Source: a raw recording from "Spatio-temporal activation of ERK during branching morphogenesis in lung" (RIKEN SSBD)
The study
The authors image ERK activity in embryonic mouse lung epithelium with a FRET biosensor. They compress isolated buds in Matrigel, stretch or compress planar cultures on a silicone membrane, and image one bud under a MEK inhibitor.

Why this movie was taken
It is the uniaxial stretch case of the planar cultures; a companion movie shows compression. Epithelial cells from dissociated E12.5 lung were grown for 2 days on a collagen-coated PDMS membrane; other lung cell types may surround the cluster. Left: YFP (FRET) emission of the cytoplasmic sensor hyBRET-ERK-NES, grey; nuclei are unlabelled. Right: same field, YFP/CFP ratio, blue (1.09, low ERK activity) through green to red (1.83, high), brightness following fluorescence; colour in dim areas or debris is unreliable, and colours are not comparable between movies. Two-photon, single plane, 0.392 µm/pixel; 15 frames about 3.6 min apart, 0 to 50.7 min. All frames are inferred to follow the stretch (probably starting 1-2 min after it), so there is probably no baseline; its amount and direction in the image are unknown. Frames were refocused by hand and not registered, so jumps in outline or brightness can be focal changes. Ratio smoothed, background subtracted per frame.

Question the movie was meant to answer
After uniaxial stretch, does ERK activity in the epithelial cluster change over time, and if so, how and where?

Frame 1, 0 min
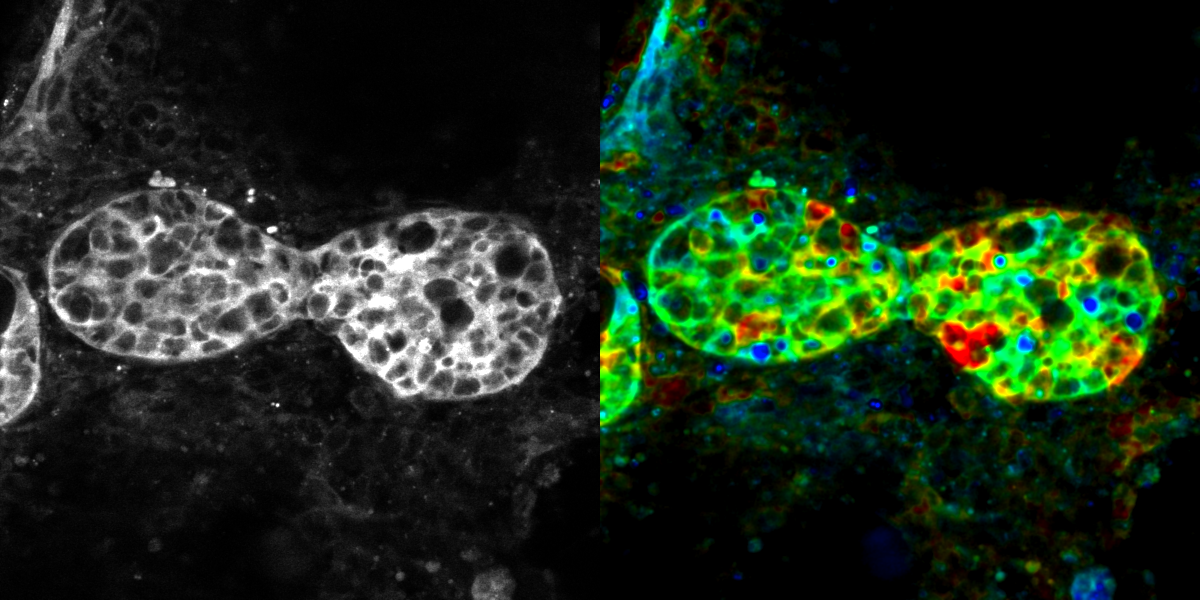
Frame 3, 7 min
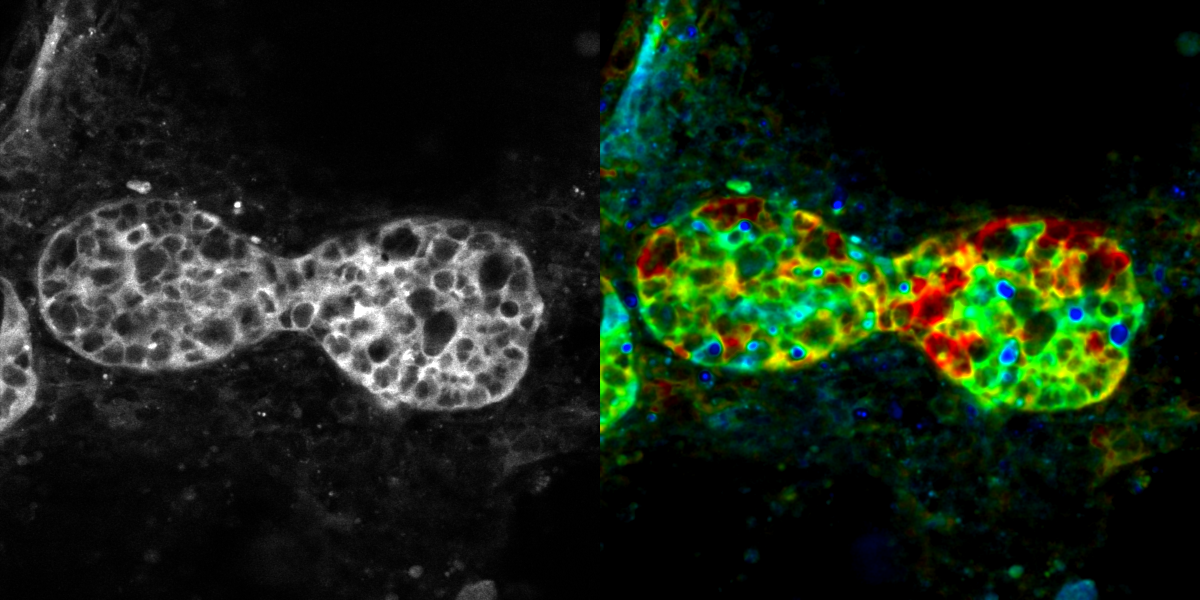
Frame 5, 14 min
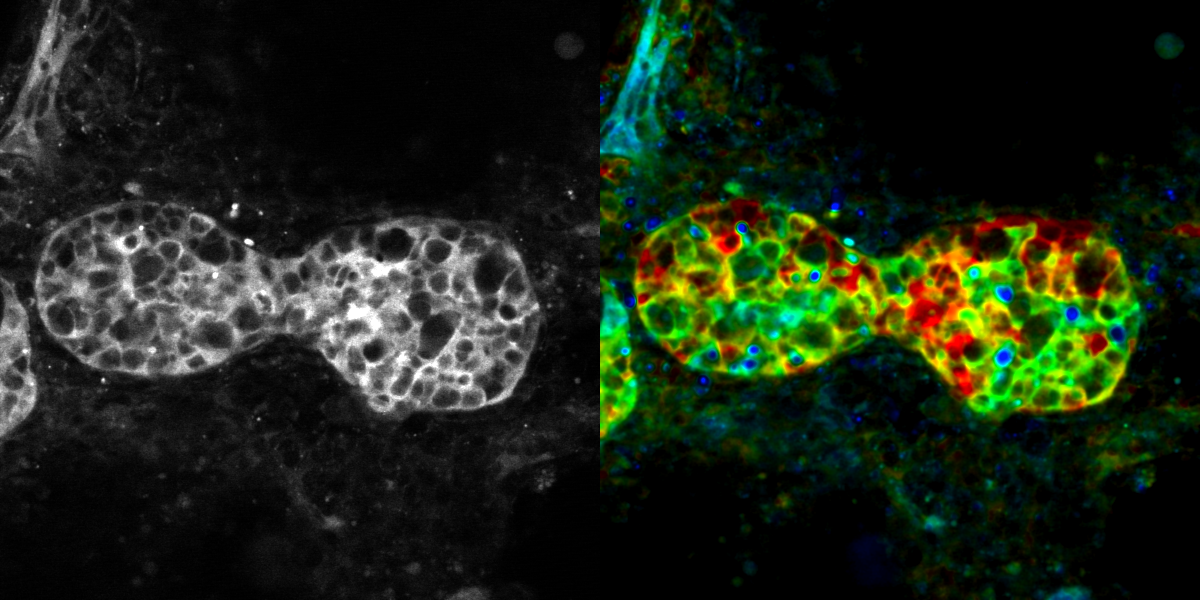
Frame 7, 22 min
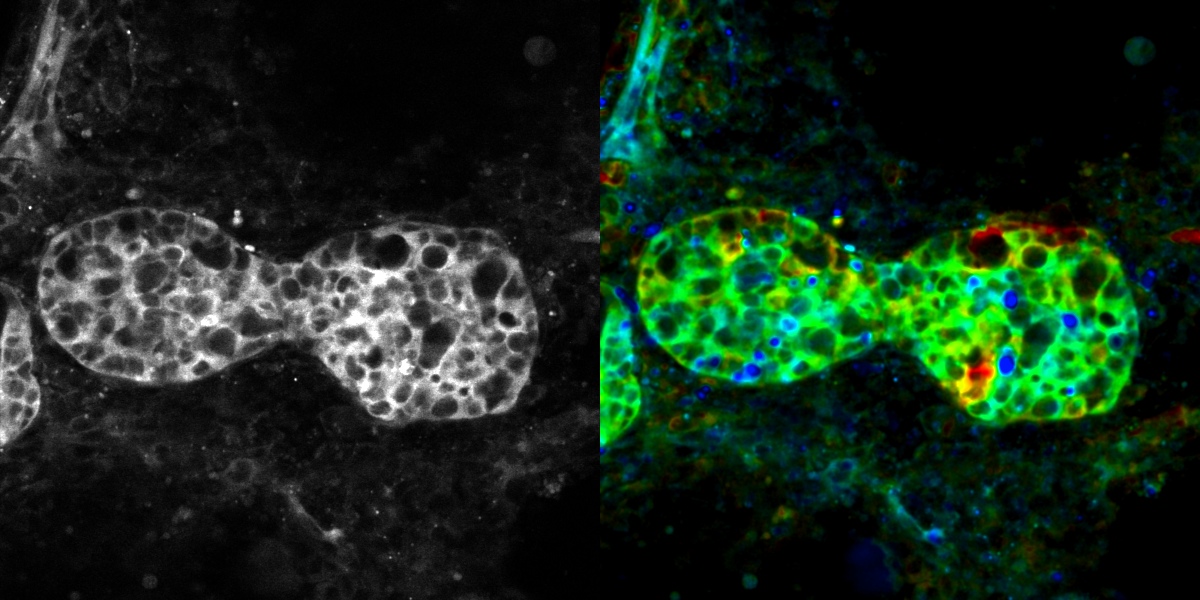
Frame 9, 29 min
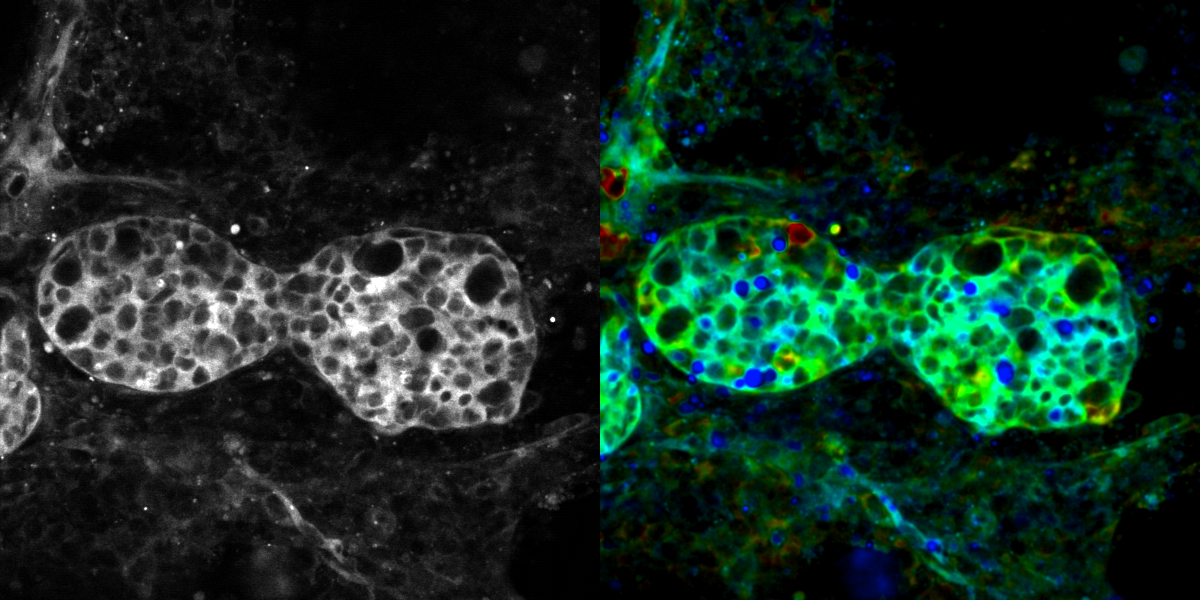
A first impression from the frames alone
Patches that switched ERK on at different times switch it off together. The frames show staggered onsets: the original group is active at 0 min, cells beside the neck by about 7 min, and the second lobe's neck-side margin by about 11 min. Most of these patches then fall within one or two intervals, between 14 and 22 min. If each cell's feedback clock started at its own activation, late starters should last longer. A near-common shut-off points instead to loss of a shared input (strain relaxing, a diffusible ligand or ATP running out, recovery from handling) or to tissue-wide coupling. A few patches outlast the rest: the late group beside the original one, and one long edge. They could be places where input persists. The notes offer feedback and mechanical relaxation as equal options; comparing onset and offset spread could separate them. The 3.6 min interval and a focal step are the main weaknesses.

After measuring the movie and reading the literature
Late-starting ERK patches also decline late
In one stretched lung epithelial cluster, 84 of 143 responding patches were seen to raise ERK activity, and among these the later starters also declined later, typically about 14 minutes after starting, which argues against one common switch-off; the other 59 patches showed no measurable start and cannot test this.

What cannot be tested comes first: there is one cluster, no baseline, no unstretched control and no z-stack, and 59 of the 143 responding patches show no measurable start.

The question is whether cells that raised ERK at different times after stretch lowered it together, as if a shared stimulus had gone. The course itself is real. The cluster's mean ratio rises from 1.50 to 1.57 by 10-13 min and falls to 1.35 by about 30 min. One group is high from the first image, neck-side cells of that lobe join by 7 min, the other lobe's neck margin by 10 min, and a patch beside the original group peaks at 18 min. The fall spans several intervals, continues equally where focus is steady, and is not shared by a fibrous streak outside.

The common shut-off does not hold for the 84 patches with a visible rise. Offsets spread more than onsets (SD 3.1 against 1.9 min), and offset follows onset with slope 1.10, block-bootstrap interval 0.87-1.30. The interval is within 2 min of 13.9 in 63 of 84, and 40 of 42 late starters fall later than the early group's median. Other registrations and patch sizes, thresholds, a threshold-free test, removal of single frames and exclusion of near-saturated patches agree. Simulated common shut-off, sharp or gradual, gives slopes of 0.01-0.17; with random jitter 0.48, never 1.10 in 200 runs. The late-to-early ratio of excess signal climbs during the fall instead of staying level.

Several results go against a simple clock. At one colour level the slope is near zero; peak height explains this largely, since adjusting for it gives 0.63-0.79. Patches already high at 0 min fall at a median of 17 min and the original group at 21 min, longer than 14. A mixture in which a quarter of patches is not locally timed fits the correlation at least as well. Early and late halves differ by only 2.4 min, less than one frame interval.

What is seen is an onset-linked decline; its cause is untested. Cell-intrinsic feedback is simplest, but short local inputs arriving at different times would look the same. Spread from the original group is not supported. Compression begins at its maximum and cannot test the point.

Stretch-induced ERK activation and epithelial ERK pulses with their own duration are known. I found no onset-offset comparison after stretch, but could not read the source paper. This is mainly a correction of the common-shut-off reading.

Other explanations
1. One common shut-off (strain relaxation, ligand or ATP loss, recovery from handling). For: most of the fall lies between 13 and 27 min, and the no-rise patches fall in the same period. Against: slope about 1 versus 0.01-0.17 in simulations, including a gradual shared decline; rising late/early excess; no shape step (visible length 508 to 504 px over frames 5-8). Sole cause in the 84 patches 0.1; contributor 0.5.
2. Short local input arriving at different times (ligand or mechanical). For: also gives slope 1. Against only the version spreading from the original group: onset does not increase with distance (rho -0.23; -0.52 in right lobe). Not excluded, 0.35.
3. Focal change between 13 and 18 min. Against: equal mean fall (-0.070) at the next step, where registered correlation is 0.938; cavities recognisable; slope 1.10 with frame 6 removed. Sole cause of the fall 0.05.
4. Bleaching, background or display drift. Against: fibrous streak 1.30 to 1.28 over frames 4-7 while the cluster falls. For: the neighbouring epithelial cluster at the image edge falls too (1.52 to 1.29), although it is also stretched tissue. 0.05.
5. Half-maximum, smoothing, clipping or overlap artefact. Against: simulations, block bootstrap, unclipped subset, threshold-free test. 0.1.
6. Handling as the stimulus. No unstretched control; compression also starts high and falls. Not excluded.

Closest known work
Nearest: PMC5112504 (opened), 50% uniaxial stretch raises ERK FRET in urothelial cells within 15 min, transferable by medium and dependent on ATP signalling. Same stimulus type and readout; different tissue; no onset-offset comparison in passages read. Left as new: offset following onset after one stretch, in lung epithelium.
PMC5988836 (opened): intestinal epithelial ERK pulses, spontaneous or passed from neighbours, duration comparable to cultured cells and prolonged by a BRAF inhibitor; no stretch. So pulses with their own duration are known.
PMC5206726 (opened): model in which feedback makes ERK pulse duration depend on dose.
PMC8883488 (opened): review; stretch activates ERK in several tissues; EGFR autophosphorylation peaks 1 min after stretch in MDCK.
PMC9162487 (opened), cyclic stretch and ERK in airway smooth muscle; PMC7935486 (opened), stretch-to-ERK model in cochlear duct; PMC10530101 (opened), Piezo1-EGFR-ERK at fixed times; PMC11308913 (opened), method for collective ERK events; PMC11364422 (opened), ERK and curvature in lung. None had this comparison in the passages read.

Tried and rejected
Fixed ratio thresholds seemed to support a common shut-off but are confounded by peak height. Shared gradual decline with fast, slow or jittered timing. Focus and drift as sole cause of the fall. Spread from the original group (wrong sign). Sudden shape relaxation (no step). Compression movie as a replicate (no rise). A crash in a check was repaired in a check. Processing: the movie's smoothing, per-frame background subtraction, 8-bit colour and ceiling, and the omission of 2 frames limit precision; ratios were recovered from hue. A whole-frame offset would move all patches together, so it cannot make offset follow onset; dropping frames and the unclipped subset left the slope near 1. A single plane could still exchange cells within a patch; this was not testable.

